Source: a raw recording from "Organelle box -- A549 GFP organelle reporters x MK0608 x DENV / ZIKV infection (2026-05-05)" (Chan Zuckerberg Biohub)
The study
Live human lung adenocarcinoma A549 cells carrying one GFP organelle marker and one mCherry virus reporter are imaged with no infection, dengue (DENV) or Zika virus, with the antiviral MK-0608 or its solvent DMSO.

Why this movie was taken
It is one of 16 fields of the uninfected, DMSO (vehicle) control, well D2; fields may overlap and are not independent replicates. Top left: GFP-G3BP1 (stress granule marker), a maximum projection that may not span the cells' whole depth. Top right: label-free phase, one plane. Bottom left: mCherry pAL40, a DENV infection sensor; from general knowledge, such sensors are anchored in the endoplasmic reticulum and move into the nucleus when cut by viral protease. Bottom right: merge, GFP green, mCherry magenta. Spinning-disk confocal, 0.353 µm per pixel; four frames at 0, 6, 12 and 18 h after the first. Cells can move, divide or detach unseen between frames. Fluorescence is reduced in size, at fixed contrast with gamma 0.7; the brightest parts can saturate. Bleaching, drift and focus are uncorrected.

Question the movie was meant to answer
Without virus or antiviral, how are G3BP1 and the sensor distributed in the cells, and do these, cell shape or cell number change over 18 h?

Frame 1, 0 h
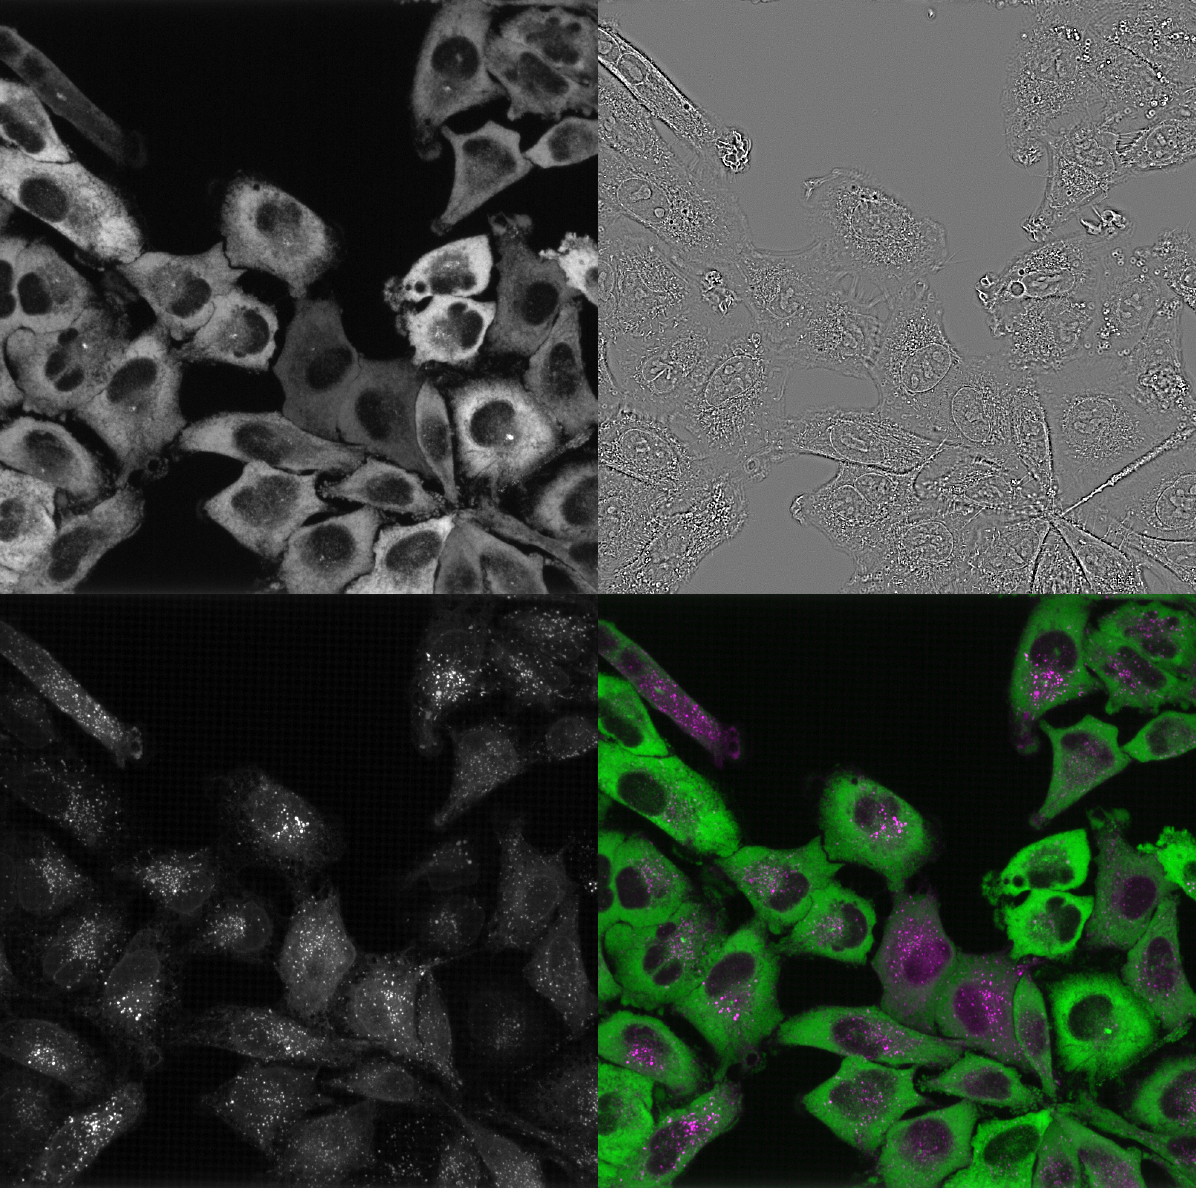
These A549 cells are uninfected epithelial tumour cells in vehicle, so they set the baseline for two reporters. G3BP1 is an RNA-binding protein that normally stays dispersed in the cytoplasm. When translation initiation stalls, it condenses with untranslated mRNA into stress granules. The sensor should stay tethered to the ER unless dengue protease cuts it and frees mCherry to enter the nucleus. Watching for 18 h tests whether culture, imaging or DMSO alone would mimic either response.

At the start, the cells show no widespread stress response: G3BP1 fills the cytoplasm smoothly and leaves the nuclei dark. A few cells have one or a few small bright foci, such as a spot beside one nucleus, too sparse to call a typical stress granule response. G3BP1 level varies between neighbours, probably through uneven expression.

The sensor forms a faint cytoplasmic haze, net-like at some thin cell edges, and thin rims around most nuclei, as expected if it sits in the ER and nuclear envelope. It also forms puncta clustered beside many nuclei. These may be lysosomes, where mCherry resists acid quenching (PMC3931630), though no marker confirms this. A weak glow over the nuclei, strongest in two central low-G3BP1 cells, could be ER above or below the nucleus or slight leakage; without virus it is the background against which cleavage must be judged.

Most cells are spread in a patchy, subconfluent layer, with over a quarter of the field bare and open to migration. Two adjoining G3BP1-bright cells are compact, one with vacuoles and blebs at its edge, possibly stressed.

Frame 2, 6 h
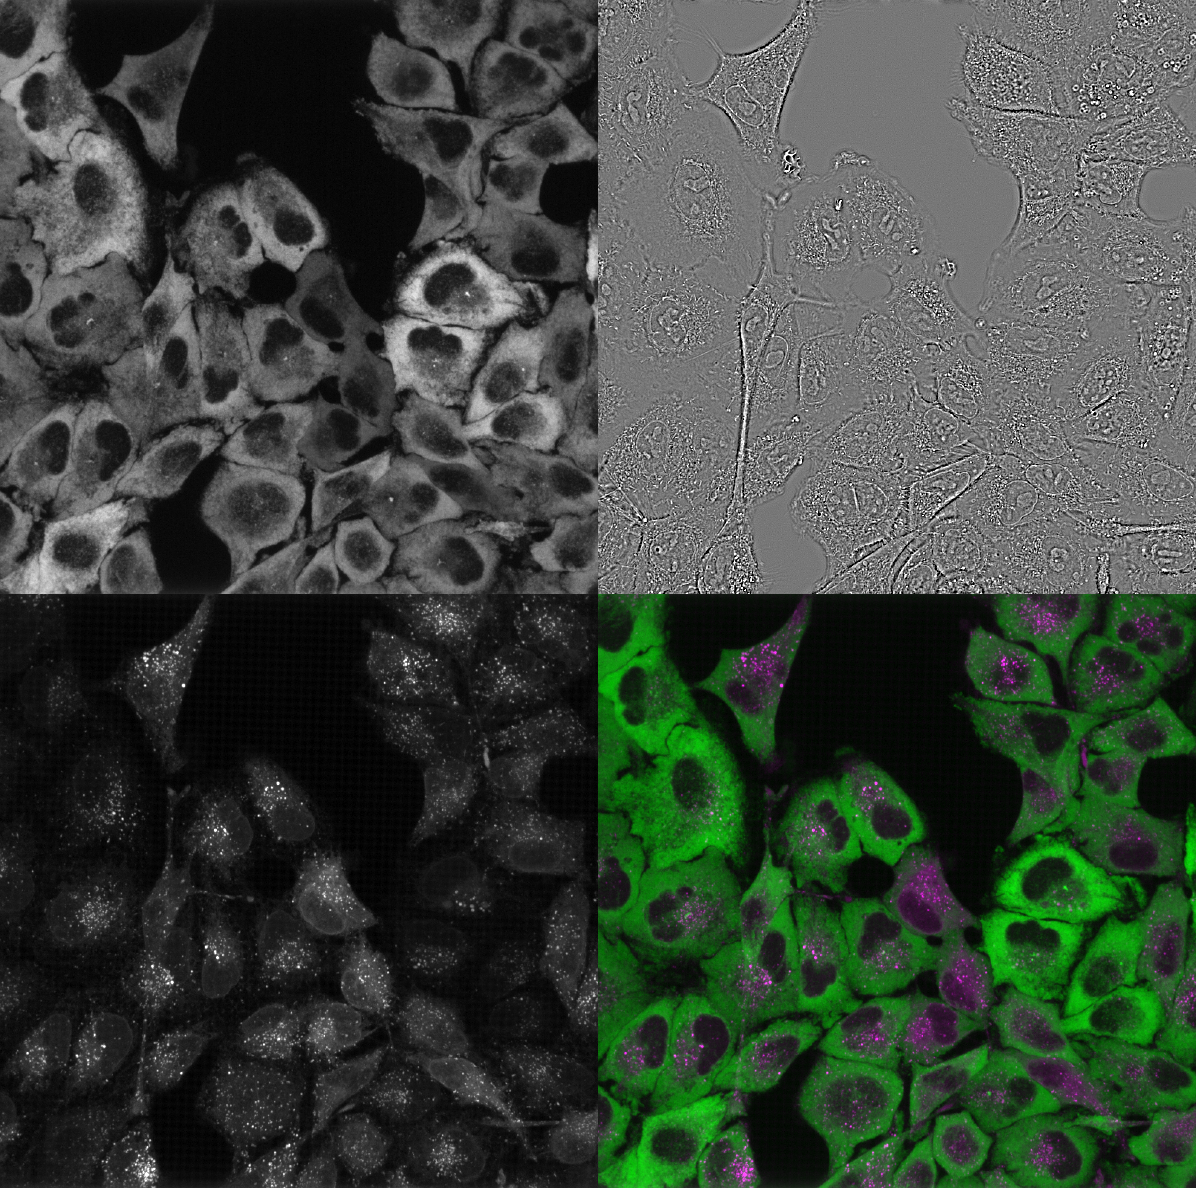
The cells are spreading, migrating and probably dividing, turning patchy islands into a more continuous layer. Cells in view rise from about 37 to 50 and the bare area halves, to about 14% of the field; the large upper gap remains. A gain of about a third in 6 h is more than division alone would be expected to give at the roughly 21 h between mitoses reported for A549 cells (PMC4964947), so some newcomers probably crawled in from outside. Six hours between frames hides any mitosis. Division may still contribute: where two central low-G3BP1 cells lay, there are now three smaller ones.

The two G3BP1-bright cells appear to have recovered: they are broader and flatter, covering nearly twice the area, and the vacuolated, blebbing edge is gone. Their earlier compact shape was therefore probably transient, perhaps incomplete spreading after division, rather than lasting injury.

G3BP1 remains dispersed and excluded from nuclei, giving no sign of widespread translational arrest. Several cells have a lone dot or short streak beside the nucleus, perhaps near the centrosome, unlike the many scattered granules of a typical stress response.

The sensor is unchanged in pattern: puncta, cytoplasmic haze and the rims around most nuclei seen at the start. The rims fit anchoring in the ER and nuclear envelope. They do not settle whether the weak glow over the nuclei is overlying ER or a small free pool, but it has not grown, so nothing suggests cleavage.

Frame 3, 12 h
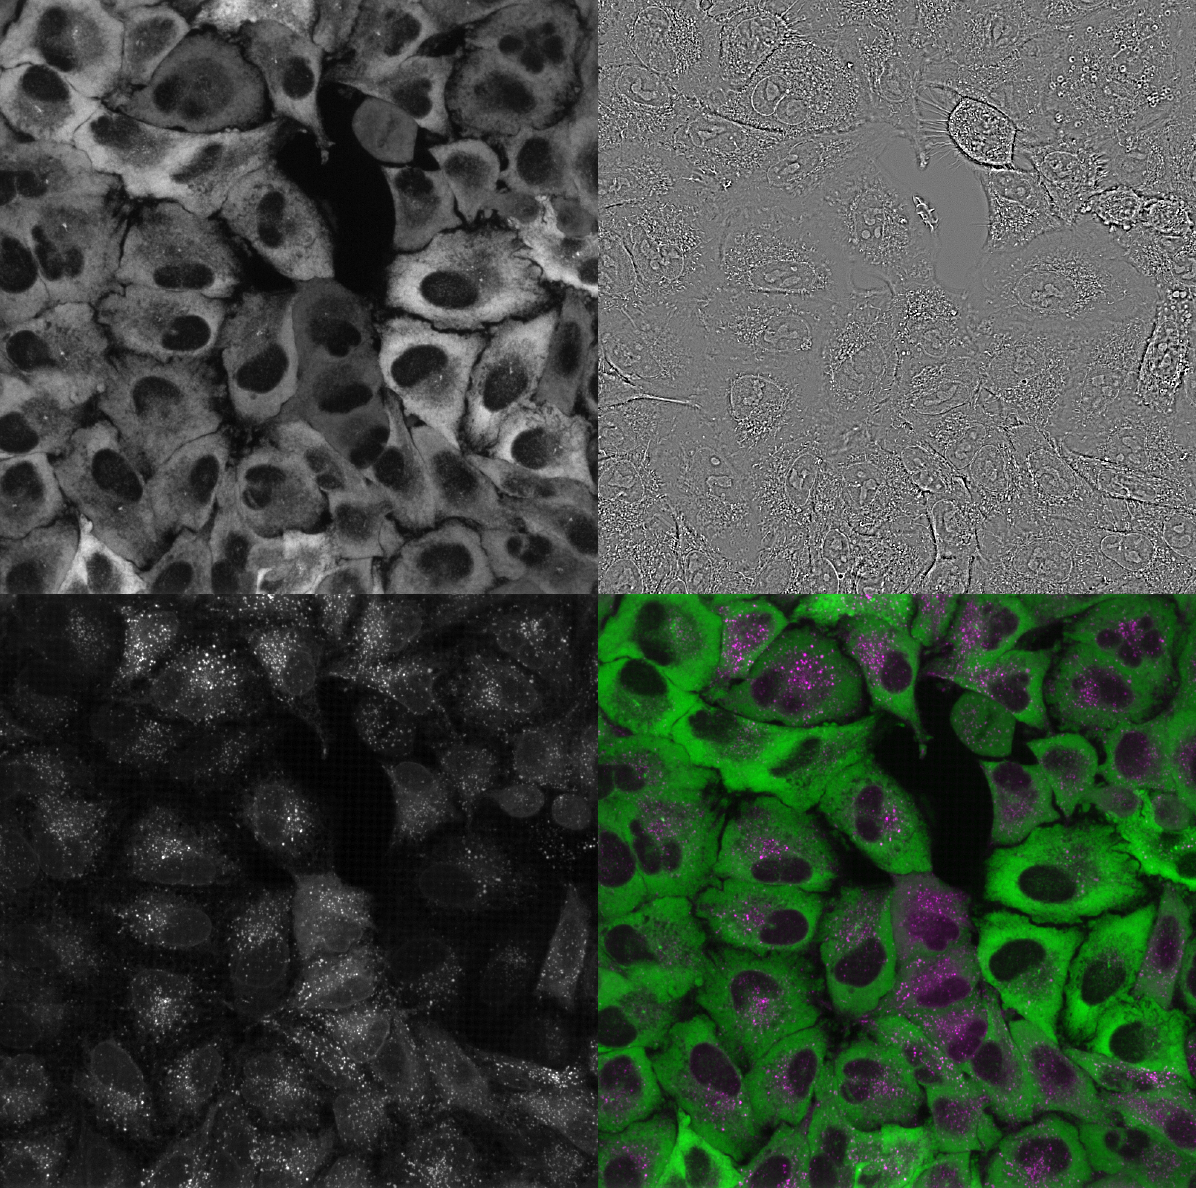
The cells keep closing the gaps while also dividing, which now gives direct support for the proliferation suspected at 6 h. One cell at the edge of the upper gap has rounded up, held by thin retraction fibres. Its G3BP1 fills the whole cell body with no nuclear void, apart from a faint dark band, and its sensor puncta are scattered. This fits mitosis: the nuclear envelope has broken down, cytoplasmic proteins mix through the cell, and the band is probably condensed chromosomes. Two small, compact adjoining cells near the right edge share low G3BP1 and bright, diffuse sensor, so they may be sisters from a recent division; but their edges bleb, so they could instead be stressed or dying.

The upper gap has shrunk to a narrow cleft as cells spread and migrate into it, and the smaller lower gap is gone, leaving about 3% of the field bare. Cells in view now number about 57. The formerly compact G3BP1-bright cells, if these are the same two, are flatter still, further supporting recovery.

G3BP1 stays dispersed, with isolated foci about as frequent as before, so crowding and 12 h in vehicle have not triggered stress granules. The sensor remains in perinuclear puncta, haze and nuclear rims without widespread nuclear accumulation.

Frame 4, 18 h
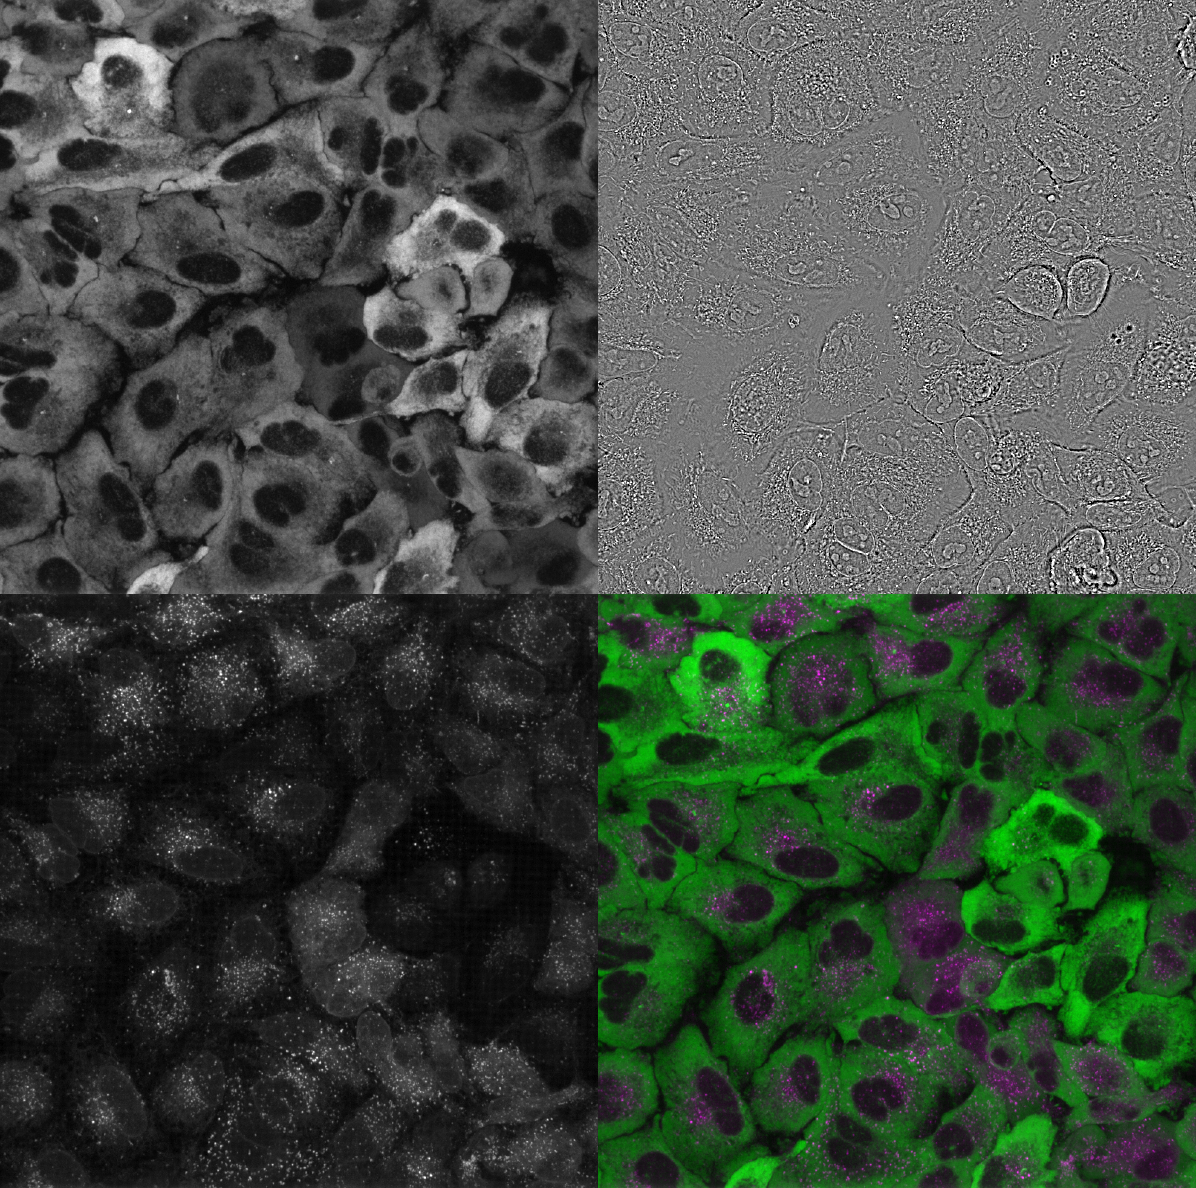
The cells have now closed the layer: neighbours spread and migrated into the cleft, leaving narrow seams and almost no bare surface. A dim patch beside the G3BP1-bright group appears covered by thin cell edges. The rounded mitotic cell is gone, but its daughters cannot be identified. Two small, rounded cells now sit side by side among the bright cells, each with a small, indistinct nucleus. They are probably new daughters rebuilding their nuclei. They lie where a broad, flat G3BP1-bright, low-sensor cell lay at 12 h and also carry little sensor, so that cell may be their mother, though its division fell between frames.

Several cells have lobed or multiple nuclei, as before, perhaps from division errors common in tumour lines. Two small round bodies within the low-G3BP1 cluster, one a G3BP1 ring around a dark centre, may be engulfed or dying cells. A third rounded body, with a rough, ruffled outline, lies over another low-G3BP1 cell near the lower edge, so some cells may be dying or being pushed out as the layer fills.

G3BP1 remains dispersed, with only isolated dots. Its level beside the nuclei has fallen gradually, by about a fifth since 0 h, which could reflect bleaching, focus or changing cell shape as well as protein loss. The sensor keeps its puncta, haze and nuclear rims, still strongest in the low-G3BP1 cells. Over 18 h, vehicle and crowding therefore produced neither a widespread stress granule response nor widespread nuclear sensor accumulation.

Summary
These uninfected A549 cells behaved as a growing epithelial population, closing gaps by spreading, migrating and dividing. At 0 h the layer was patchy, and two G3BP1-bright cells were compact, one with vacuoles and blebs. By 6 h more cells occupied the field, and the bright pair had flattened. At 12 h a rounded cell on retraction fibres, with G3BP1 throughout its body, was probably in mitosis. By 18 h the layer was nearly continuous, and two small rounded cells were probably new daughters.

G3BP1 is known to condense with untranslated mRNA when translation initiation stalls. Here it stayed dispersed in the cytoplasm and out of interphase nuclei, so no frame suggests widespread translational arrest. The sensor, expected to sit in the ER until viral protease cuts it, formed haze, perinuclear puncta and rims around most nuclei from 0 h onward. The rims fit ER and nuclear envelope anchoring, while the puncta may be lysosomal. A weak glow over nuclei, also present in other uninfected fields, is background that a cleavage assay must exceed.

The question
Partly answered. All four frames show G3BP1 dispersed in the cytoplasm with only isolated dots, and the sensor in haze, puncta and rims without widespread nuclear accumulation. Cells in view rose from about 37 to 50, 57 and 61, and bare area fell from about 27% to 14%, 3% and under 1%. The 12 h frame supports division. The jump in the first 6 h is more than expected from division alone at the roughly 21 h between A549 mitoses reported elsewhere (PMC4964947), so migration into the field probably contributes and the growth rate is unknown. Shapes shifted from separated cells to closely packed neighbours. G3BP1 beside the nuclei dimmed gradually, by about a fifth, as it also did in other vehicle fields; bleaching, focus or cell shape could explain it. Six-hour gaps could hide brief stress granules. One field without untreated or infected comparisons cannot isolate DMSO's effect or prove the sensor works; a similar ER-anchored sensor moved into nuclei from about 8 h after dengue infection in other cells (PMC9640912).

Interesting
1. In this field reporter levels tend to oppose each other: G3BP1-bright cells carry little sensor, and low-G3BP1 cells carry more. The trend is moderate and did not hold consistently in three other vehicle fields, so it is probably local rather than a rule. Related neighbours inheriting similar transgene expression could cause it, a guess. Frequent-interval tracking and single-cell quantification across wells would test it.

2. Many cells have lobed or multiple nuclei, including one near the upper right in all four frames, probably the same cell, so such cells can persist for 18 h. Failed cytokinesis or missegregation could cause this. The shapes are clear and recur in other vehicle fields, the cause uncertain. A DNA and lamin label with imaging every few minutes, compared with parental cells, would separate division errors from an effect of the reporters.

3. At 18 h, a G3BP1 ring around a dark centre lies within the low-G3BP1 cluster, and two other round bodies lie in or over low-G3BP1 cells nearby. They may be engulfed cells, dying cells or small cells on top; confidence is low. Membrane labelling, z-stacks and a caspase reporter would distinguish these.

